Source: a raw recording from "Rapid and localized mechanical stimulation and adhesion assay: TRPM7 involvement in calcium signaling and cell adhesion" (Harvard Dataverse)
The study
The authors vibrate a soft gel beside cultured human umbilical vein endothelial cells (HUVECs) with a glass probe and image intracellular calcium. One series varies the gel coating; another compares TRPM7 siRNA with non-targeting siRNA.

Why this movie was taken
It is one of many single-field recordings collected to compare conditions, not selected for what it shows. It belongs to the coating series, fully coated control: 20 kPa polyacrylamide, crosslinker-activated, full fibronectin, no siRNA, 37 C. Left: DIC. Right: same field, YPet/ECFP ratio of the Cameleon calcium sensor (higher = more calcium), log colour scale: blue 1.5 or less, cyan 2.0, green 2.7, yellow 3.7, red 5 or more. Brightness follows sensor fluorescence; colour in dim areas is unreliable. 40x widefield; pixel size about 0.4 µm (inferred). 36 frames over 0-769 s, unevenly spaced: every 30 s to 120 s, a gap to 223 s, then about 5-10 s, and 30 s again from 379 s. The stimulus (about 207 Hz, probe set about 6 µm from the cell edge, then lifted) falls in the gap between frames 5 and 6 and is not filmed; probe position is not logged. Fluorescence smoothed and background-subtracted; no bleach or drift correction.

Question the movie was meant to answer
Does the calcium ratio differ before and after the vibration, and if so where and when?

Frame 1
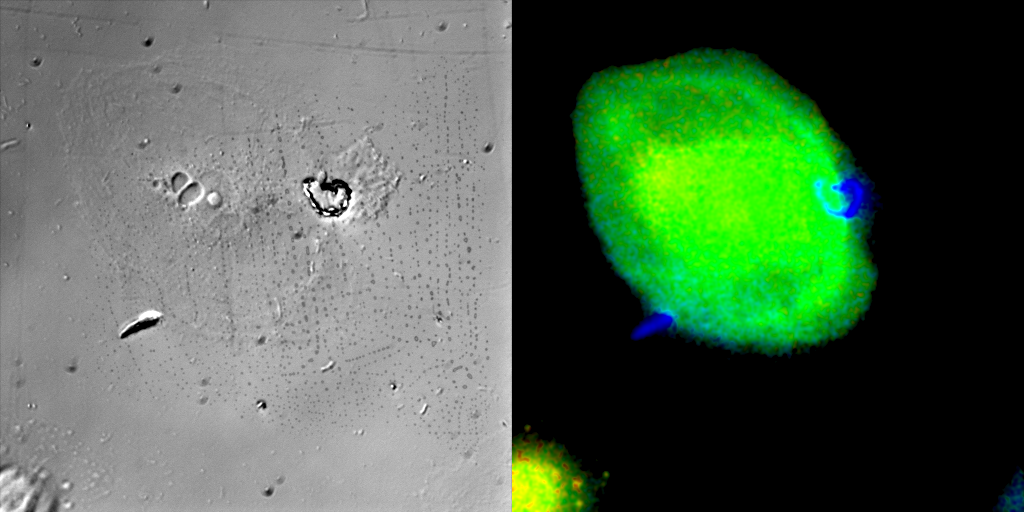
A single endothelial cell (HUVEC) lies flat and widely spread on a fibronectin-coated gel, which its integrins and actin cytoskeleton can grip, so movement of the gel can reach the cell through its adhesions. Resting endothelial cells generally keep cytosolic calcium near 100 nM by pumping it out of the cell and into the endoplasmic reticulum. Stretch can raise it by opening membrane channels, TRPM7 being the candidate tested in this study, or by IP3-driven release from stores. Calcium binding to the Cameleon brings its ECFP and YPet together and raises the ratio. The experiment asks whether shaking the gel near the cell edge triggers such a rise.

Before stimulation, the cell appears to be at baseline: the ratio is fairly even at about 2.7, slightly higher over the thick centre and lower toward parts of the thin rim. That gradient probably owes more to weak signal and background at the margin than to a real calcium difference. In DIC, round vacuole-like bodies sit in the central region. The very low-ratio crescent and rod coincide with refractile debris, so they do not report calcium. A rounder, partly visible neighbour reads higher, perhaps from higher resting calcium or its thickness. One frame cannot show whether this baseline is steady.

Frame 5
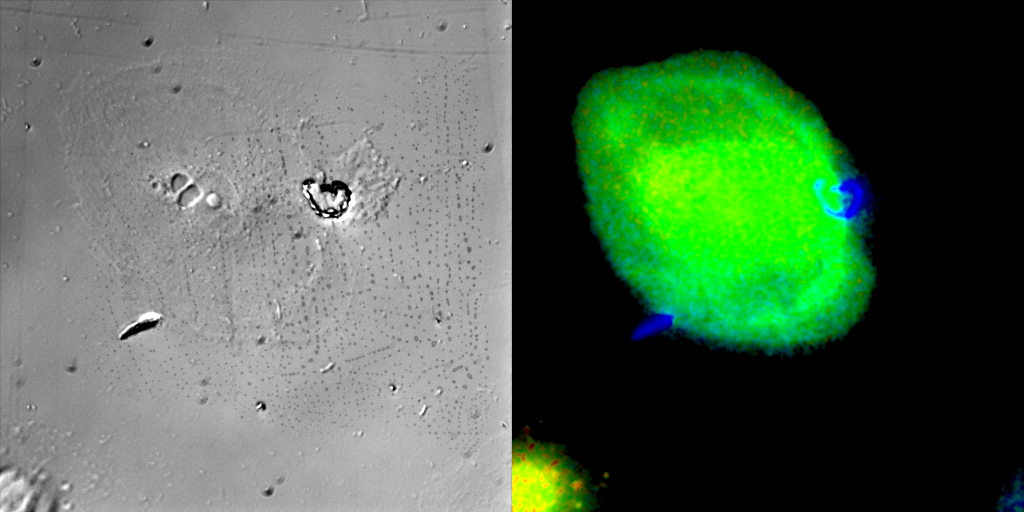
The endothelial cell holds its cytosolic calcium steady, so the single-frame baseline from the first note now looks reliable. Across all five pre-stimulus frames the Cameleon ratio stays at about 2.9 to 3.0 over the thick centre and 2.4 to 2.7 along the margins, with no spike, oscillation or travelling wave. At this sampling, however, a transient lasting only a few seconds could be missed. Calcium entry and leak from stores are probably being balanced by pumps in the plasma membrane and endoplasmic reticulum. The centre and lower rim end marginally lower, but that change is within frame-to-frame flicker, and YPet bleaching could produce it.

The cell also keeps its spread outline and its vacuole-like bodies, with no sign of contraction or detachment. The neighbour stays higher, near 3.5, and its shifting high-ratio specks may be vesicles moving between the two exposures rather than calcium puffs.

By the recording schedule this fifth frame falls at about 120 s, and it is the last before the vibration.

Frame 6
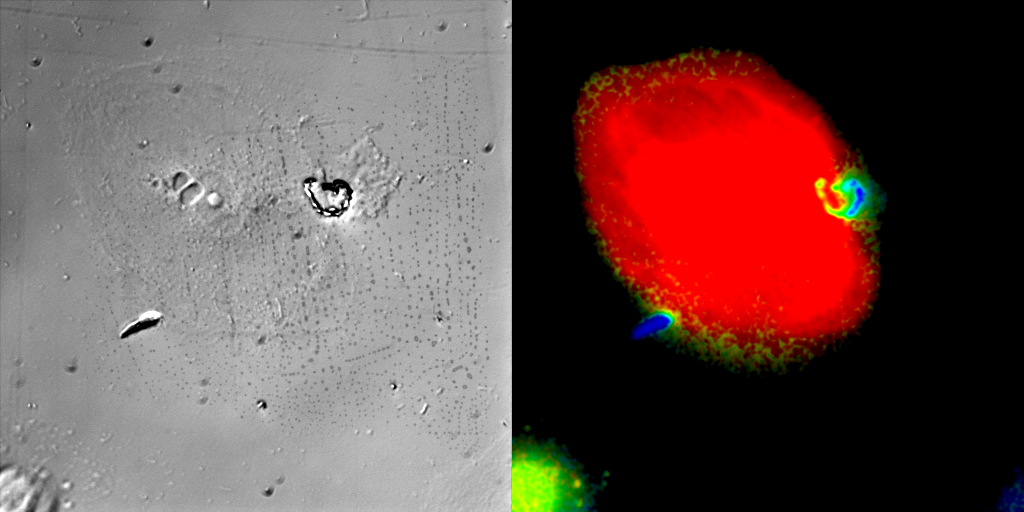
The endothelial cell has gone from resting to strongly raised calcium, as expected if shaking the gel triggered calcium signalling. By the recording schedule this is the first frame after the unfilmed vibration, about 223 s. The Cameleon ratio has risen from about 2.9 to 5 or more over the whole centre, far beyond baseline flicker; the thin upper and lower rims are not yet uniformly at the top of the scale. Because the scale tops out, the true peak and any internal gradient are hidden.

The neighbour does not rise and reads slightly lower (3.5 to 3.3), which argues against a general imaging change. Force through fibronectin-bound integrins probably opened calcium channels. In earlier work with similar gel vibration, most HUVECs responded across the whole cell, and this needed both calcium entry from outside and IP3-driven store release [PMC3203865]; this frame cannot separate the two.

The cell keeps most of its outline and its sensor, so gross rupture is unlikely, but the lower side has already changed. In DIC its faint edge sits 3 to 4 µm farther in and the lamella there has turned granular, while the centre has not. A loose fragment just outside the lower right margin has also gone. The stimulus may therefore have acted from this side, and the lamella has probably begun to retract.

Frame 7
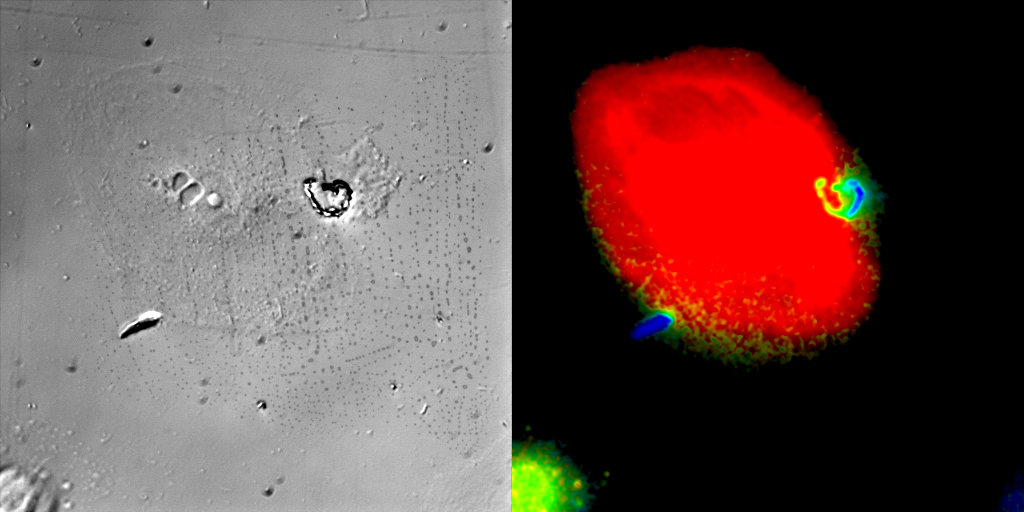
The endothelial cell is still holding its calcium high, so whatever opened during the vibration is not being cleared quickly. By the recording schedule about 6 s separate these frames, and the thick centre stays at 5 or more. Continuing entry or store release is probably keeping pace with the plasma-membrane and endoplasmic-reticulum pumps, although a partial fall could be hidden above the top of the scale.

The margins change in opposite directions. Along the upper and upper-left rim the ratio climbs from about 4.8 to the top of the scale and the sensor itself brightens by more than a fifth, so calcium is probably still filling the side that was lagging. The lower rim eases slightly, from about 4.6 to 4.5. This order fits calcium reaching the upper side last, after entering or being released elsewhere, but two frames and a saturated centre cannot trace a wave.

The neighbour stays near its earlier level. In DIC the granular lower lamella persists and its edge creeps a further 1 to 2 µm inward along part of its length, so a slow retraction seems to be under way there; the other margins hold.

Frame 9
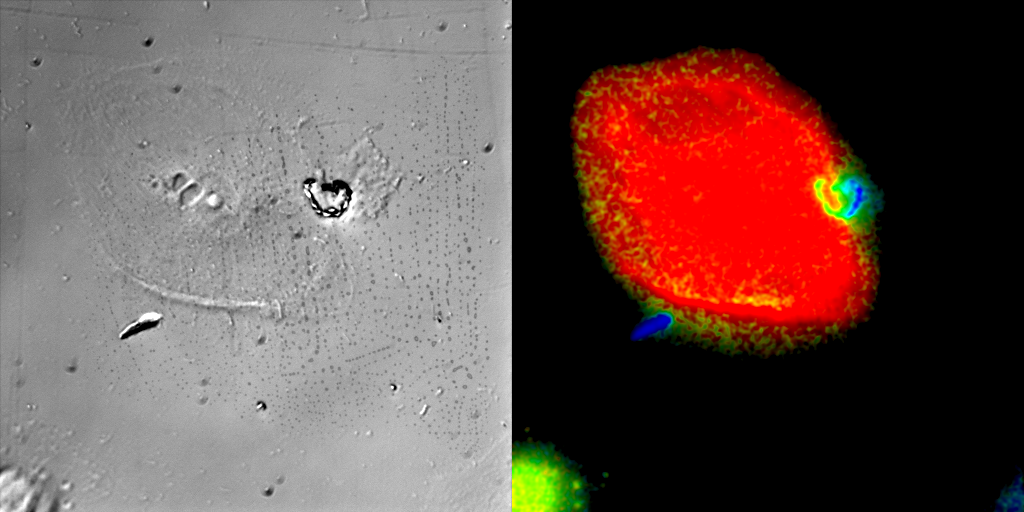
The endothelial cell is beginning to clear its calcium and, at the same time, pulls in its lower lamella. Lower-ratio mottling, sparse one frame earlier, now covers the upper and side margins and reaches the centre, so the decline looks cell-wide. Pumps are probably starting to outpace entry and release. The thin rim may fall first because it has more membrane per volume, but its dim signal also drops out of the saturated range more readily. The centre remains near the top of the scale.

Between the last two frames, about 8 s by the schedule, the faint lower edge seen in DIC jumps inward by roughly 4 to 8 µm and becomes a sharp curved ridge. Sensor signal is lost from the zone it leaves, so the lamella is retracting and its cytoplasm piling up along the new edge rather than merely folding in place. Calcium–calmodulin activating myosin light-chain kinase, so that actomyosin pulls against the adhesions, is the plausible cause; weakened adhesion on the disturbed side could help. The high-ratio band along the ridge, with a lower strip beside it, could come from movement between the two exposures, so it is weak evidence for local calcium entry.

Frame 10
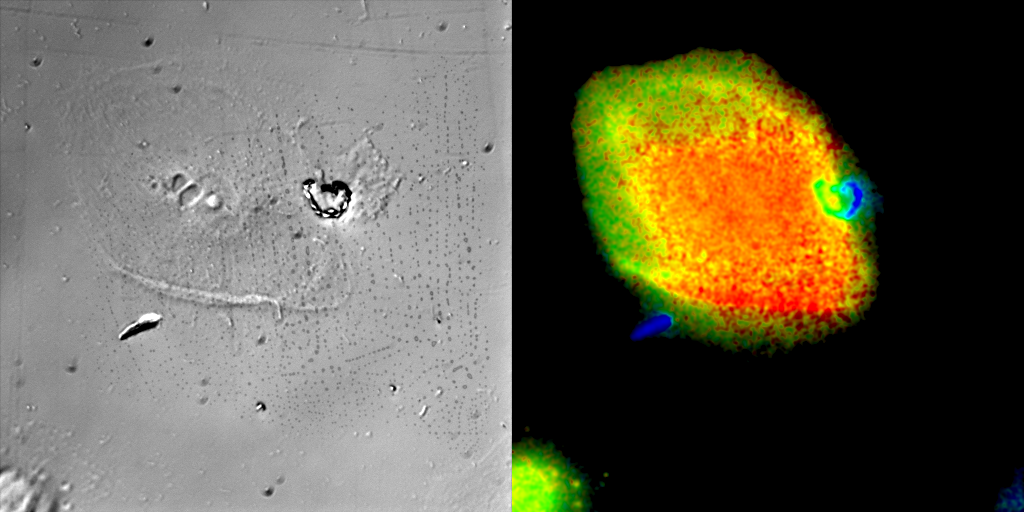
The endothelial cell is now clearing calcium quickly, with removal outpacing entry and release across most of its area. In about 8 s by the schedule, the Cameleon ratio falls from the top of the scale to roughly 4.1 to 4.4 over the thick centre, and to about 3.2 to 3.7 along the upper and left margins, most of the way back but still above their baseline near 2.7. Plasma-membrane pumps and exchangers and endoplasmic-reticulum pumps are probably acting together. A fall this fast makes a lasting membrane tear unlikely.

Clearance is uneven: the cytoplasm just inside the ridge on the lower right stays highest, near 4.4 to 4.7. Rim thinness alone therefore cannot explain the pattern. Calcium entry may persist on that side, or the thickened cytoplasm may empty more slowly, though movement between exposures could still contribute near the ridge. Whether the probe stood there is unknown.

The ridge moves another 1 to 4 µm inward and extends toward the right, so the retraction continues but is slowing, and spreads along the lower margin. The neighbour's ratio barely changes.

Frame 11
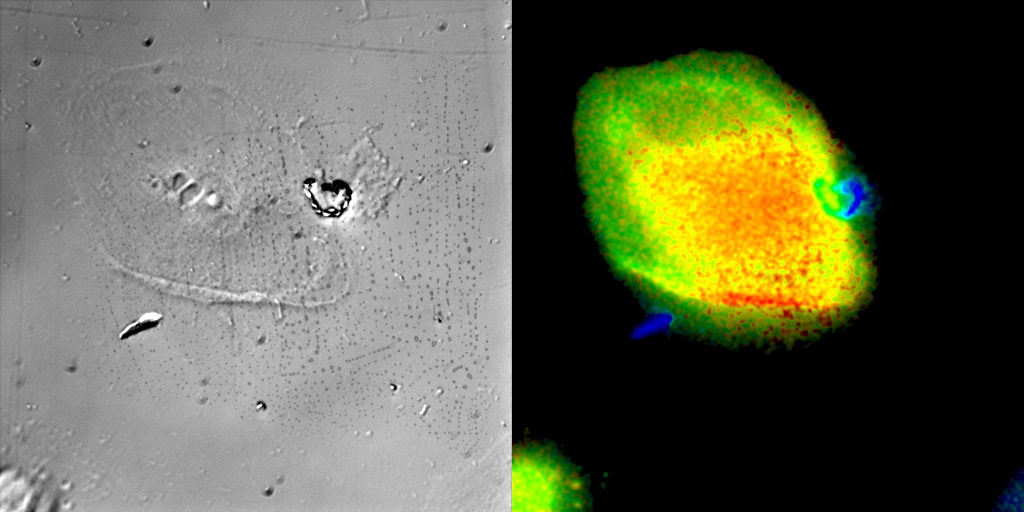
The endothelial cell continues to clear its calcium, with pumps and exchangers still ahead of entry and release. The Cameleon ratio along the upper and left margins is now about 3.1, approaching rest, while the centre falls more modestly to about 4.1. The recovered zone has spread inward from the upper left, so clearance is regional. The slower centre probably reflects more cytoplasm per area of plasma membrane. The nucleus may also lag, since its calcium must leave through the envelope, but it is not clearly resolved here.

The lower-right cytoplasm, near 4.4 one frame ago, has dropped to about 3.9, leaving only a narrow band near 4.2 along the ridge. That weakens my suggestion of persistent entry across that side; local thickness or movement between exposures fits the remaining band better.

The ridge now curves more clearly around the right side and lies about 13 µm inside the lower edge of the first post-stimulus frame. A dim skirt of sensor remains beyond it, but that skirt is itself fading and drawing in. The lower lamella has therefore retracted, probably leaving a thin remnant and adherent strands on the gel, while the upper and left margins hold. The neighbour stays steady.

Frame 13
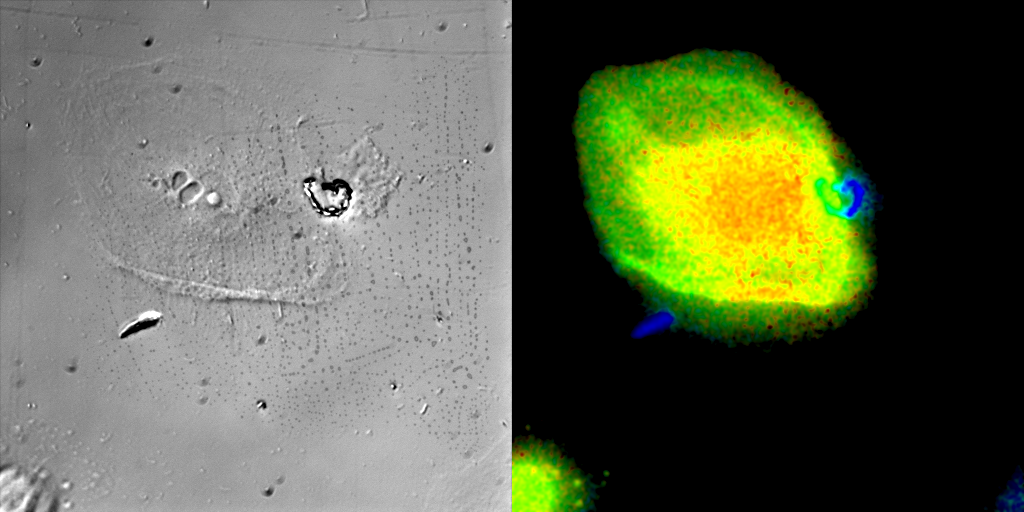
The endothelial cell keeps clearing its calcium, but more slowly than during the first sharp drop. By the schedule, these two frames are about 20 s apart. The Cameleon ratio in the mid-zone has eased to about 3.6 to 3.7, and only a compact central patch beside the vacuole-like bodies remains near 4. The outer margins, near 3.0, are already close to rest and barely change. Slowing is expected because calcium pumps and exchangers work less rapidly as their substrate falls, though some remaining entry or release could also contribute. The patch probably marks thick perinuclear cytoplasm, perhaps with the nucleus, whose outline is still not visible.

The band along the ridge has also dropped, from about 4.2 to about 3.5, although the ridge itself remains in DIC. A fixed artefact of the ridge's shape is therefore unlikely; late clearance there, or motion between exposures that has since subsided, fits better. The retraction itself is ending: the ridge moves only about 1 µm further in. Fine parallel lines now run outward from it across the vacated gel, as expected of retraction fibres still anchored at old adhesions. If myosin drew the edge in, its tension is outlasting the calcium peak, as slow myosin dephosphorylation would allow. The neighbour stays steady.

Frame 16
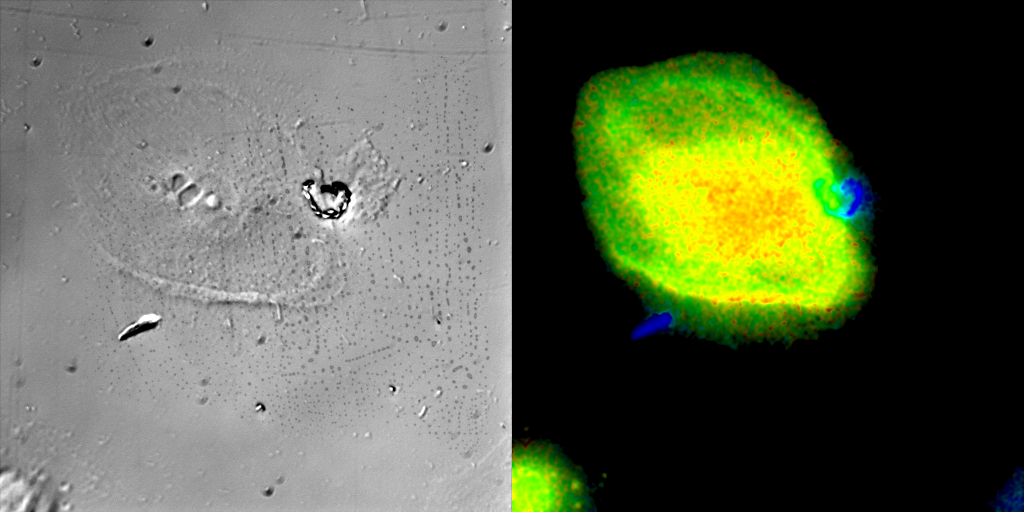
The endothelial cell has entered a slow tail of calcium recovery, with removal now only slightly ahead of entry and release. Over about 30 s by the schedule, the centre eases from about 4.0 to 3.9 and the patch there becomes smaller and less distinct, while the surrounding zone stays around 3.6 and the margins remain near 3.0. The centre is still well above its baseline of 2.9 to 3.0, so recovery is incomplete. Slower pumping at lower calcium would help explain this; store-operated entry or calcium released by mitochondria could also prolong it, but the ratio cannot distinguish these.

The ridge has stopped moving and holds its retracted position, with the dim strip beyond it unchanged. Contraction is therefore probably balanced by the remaining adhesions and fibres rather than still shortening the cell. The high-ratio line along it narrows with little change in level. A faint arc near the upper margin, present since before the vibration, is a little clearer in DIC; since stage position also shifted slightly here, a small focus change could account for that. The upper and left outline does not retract. The neighbour stays within flicker.

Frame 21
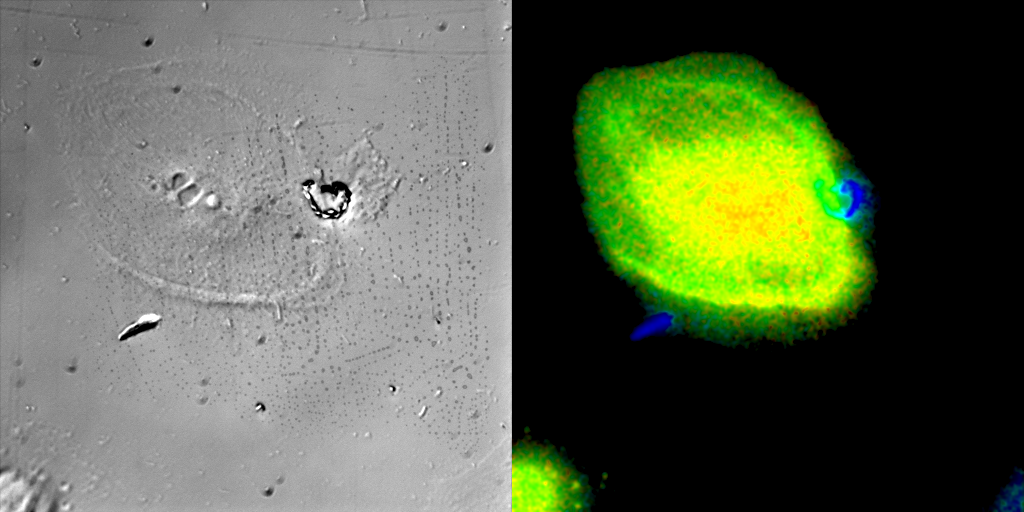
The endothelial cell's calcium is falling only slightly, so removal and supply are now almost balanced above rest. Over about 50 s by the schedule, the central Cameleon ratio eases from about 3.9 to roughly 3.7, with little further change late in the interval. The mid-zone stays around 3.5, still well above its own baseline near 2.8. This plateau could reflect store-operated entry refilling the endoplasmic reticulum, mitochondria returning calcium they took up, or pumps working slowly near their set point. The neighbour holds steady, so bleaching probably contributes little to the decline.

The fine high-ratio line along the ridge fades into a broader, milder band, supporting an origin in motion between exposures. In DIC the ridge softens and widens but moves outward by less than 1 µm, so the lamella stays retracted and any easing of tension is slight. The upper arc sharpens a little in DIC. It coincides with a brighter sensor band that was already there before the vibration, so it probably marks a standing thicker fold or seam of cytoplasm, not a new response. The upper and left outline stays put, so adhesions there appear to be holding.

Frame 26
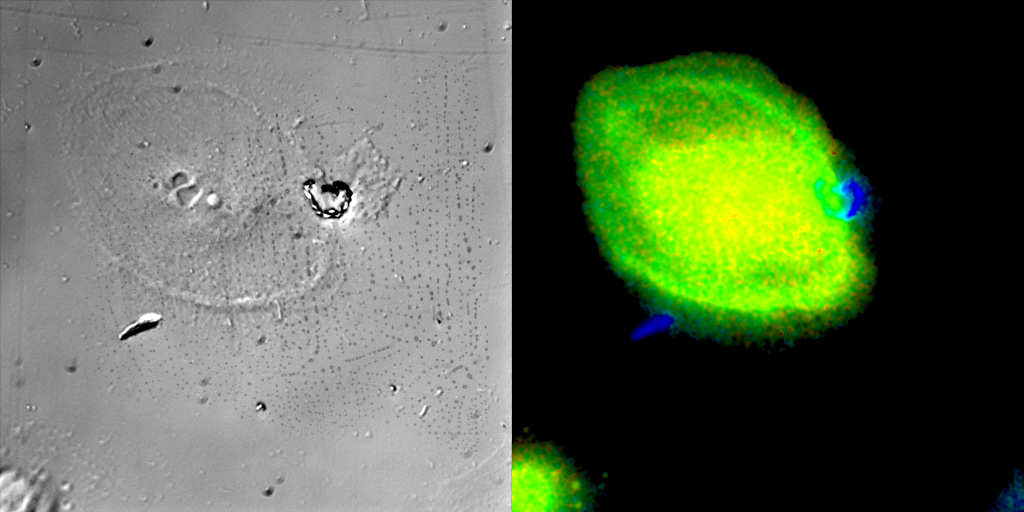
The endothelial cell is still clearing calcium, but now so slowly that the fall only just exceeds flicker, and its retracted lower margin begins to creep back out. By the schedule, roughly 110 s pass here. The central Cameleon ratio eases from about 3.7 to about 3.5, with short pauses no larger than noise. The near-balance I described earlier was therefore a slow tail rather than a true plateau. The centre remains above its baseline of 2.9 to 3.0, as expected if pumps are working near their set point against a small residual entry or leak, while the margins are already close to rest.

The lower ridge fades in DIC, most clearly on its left, and shifts about 2 to 3 µm outward, and bright sensor-filled cytoplasm moves out with it. Fine lines crossing the strip beyond the edge become more distinct. This fits local relaxation, probably as myosin light chains are dephosphorylated, with the lamella re-spreading along strands still attached to the gel. The upper arc persists, which makes a focus shift a less likely cause. The rest of the outline holds, so adhesions there appear intact. The neighbour changes by only about 2 percent, arguing against bleaching as the main cause of the central decline.

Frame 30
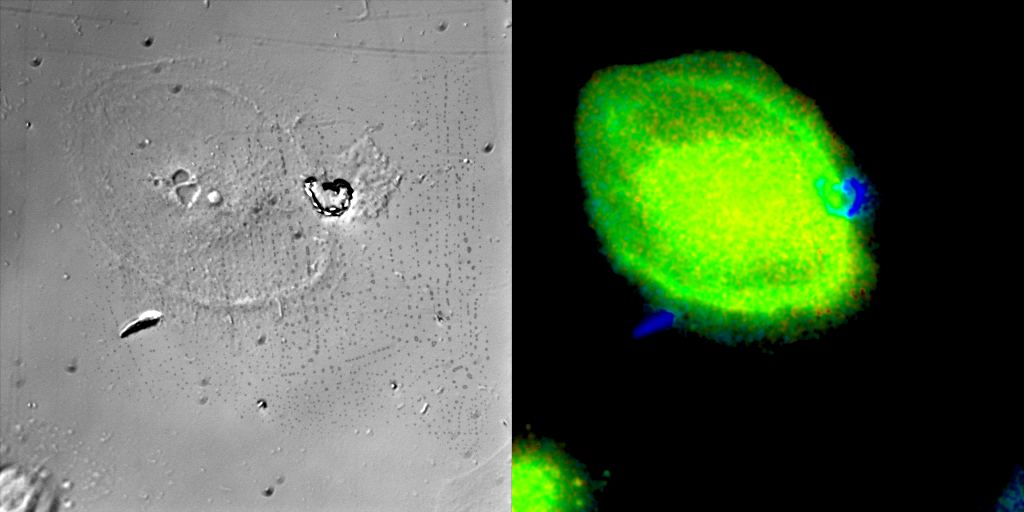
The endothelial cell is still in its slow recovery, with calcium removal only just ahead of supply. Over about 120 s by the schedule, the central Cameleon ratio eases from roughly 3.5 to 3.3, fairly evenly, while the margins fall by only about 0.1. About six minutes after the first post-stimulus frame, the centre remains a little above its baseline of 2.9 to 3.0. Pumps are probably nearing their set point against a small residual leak or store-refilling entry. No second spike or oscillation appears, so this looks like one sustained transient, although 30-s sampling could miss brief events. The neighbour also slips, by about 3 percent against 5 percent in the centre, so bleaching may account for part of this late decline.

The lower ridge continues to soften in DIC, and the margin gains no more than about 1 µm, so re-spreading is stalling well short of the original edge. The sensor band along it now stands out from the centre across a dimmer strip. A dim patch lay there before the vibration, so part of this is a thin region becoming visible again as the sensor loses its calcium-driven brightness; the band itself fits cytoplasm still heaped behind the retracted edge. The upper arc persists. The other margins hold, so adhesions there appear intact.

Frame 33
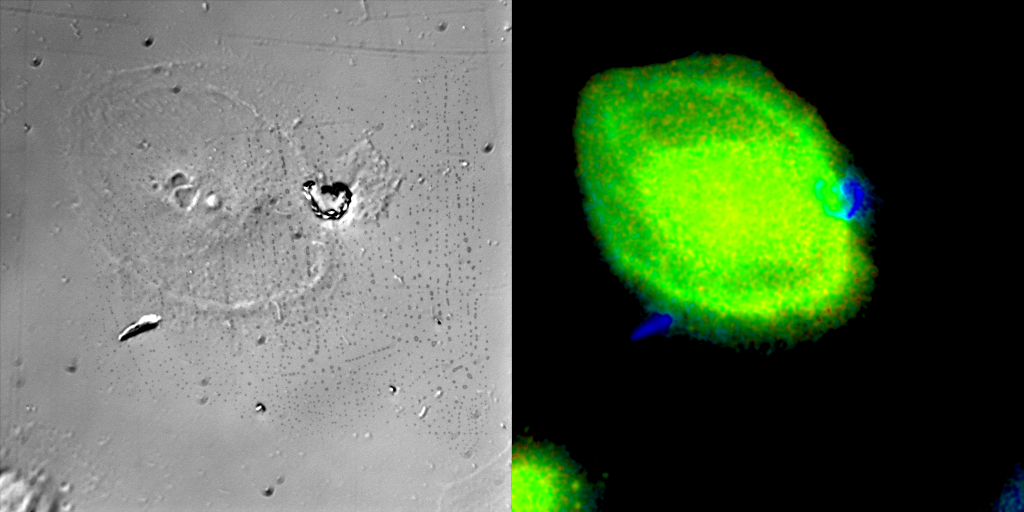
The endothelial cell has almost stopped lowering its calcium, so removal and supply are close to matched, at a level that still seems slightly above rest. Over about 90 s by the schedule, the central Cameleon ratio eases only from about 3.3 to just under 3.3. Any further fall is close to frame-to-frame flicker, and the upper and left margins hold near 2.8 to 2.9. Some seven to eight minutes after the first post-stimulus frame, the small central excess over 2.9 to 3.0 probably reflects pumps working near their set point against residual entry, perhaps store refilling. A reset resting level is also possible. The neighbour holds at 3.1 over this interval, so unequal bleaching of the two fluorophores probably adds little here. No renewed spike or regional rise appears, which fits a single sustained transient.

The lower margin neither advances nor retracts further, and the upper arc persists. The retracted shape has outlasted nearly all of the calcium decline, so it does not need high calcium to be maintained. The other margins hold, consistent with intact adhesions there.

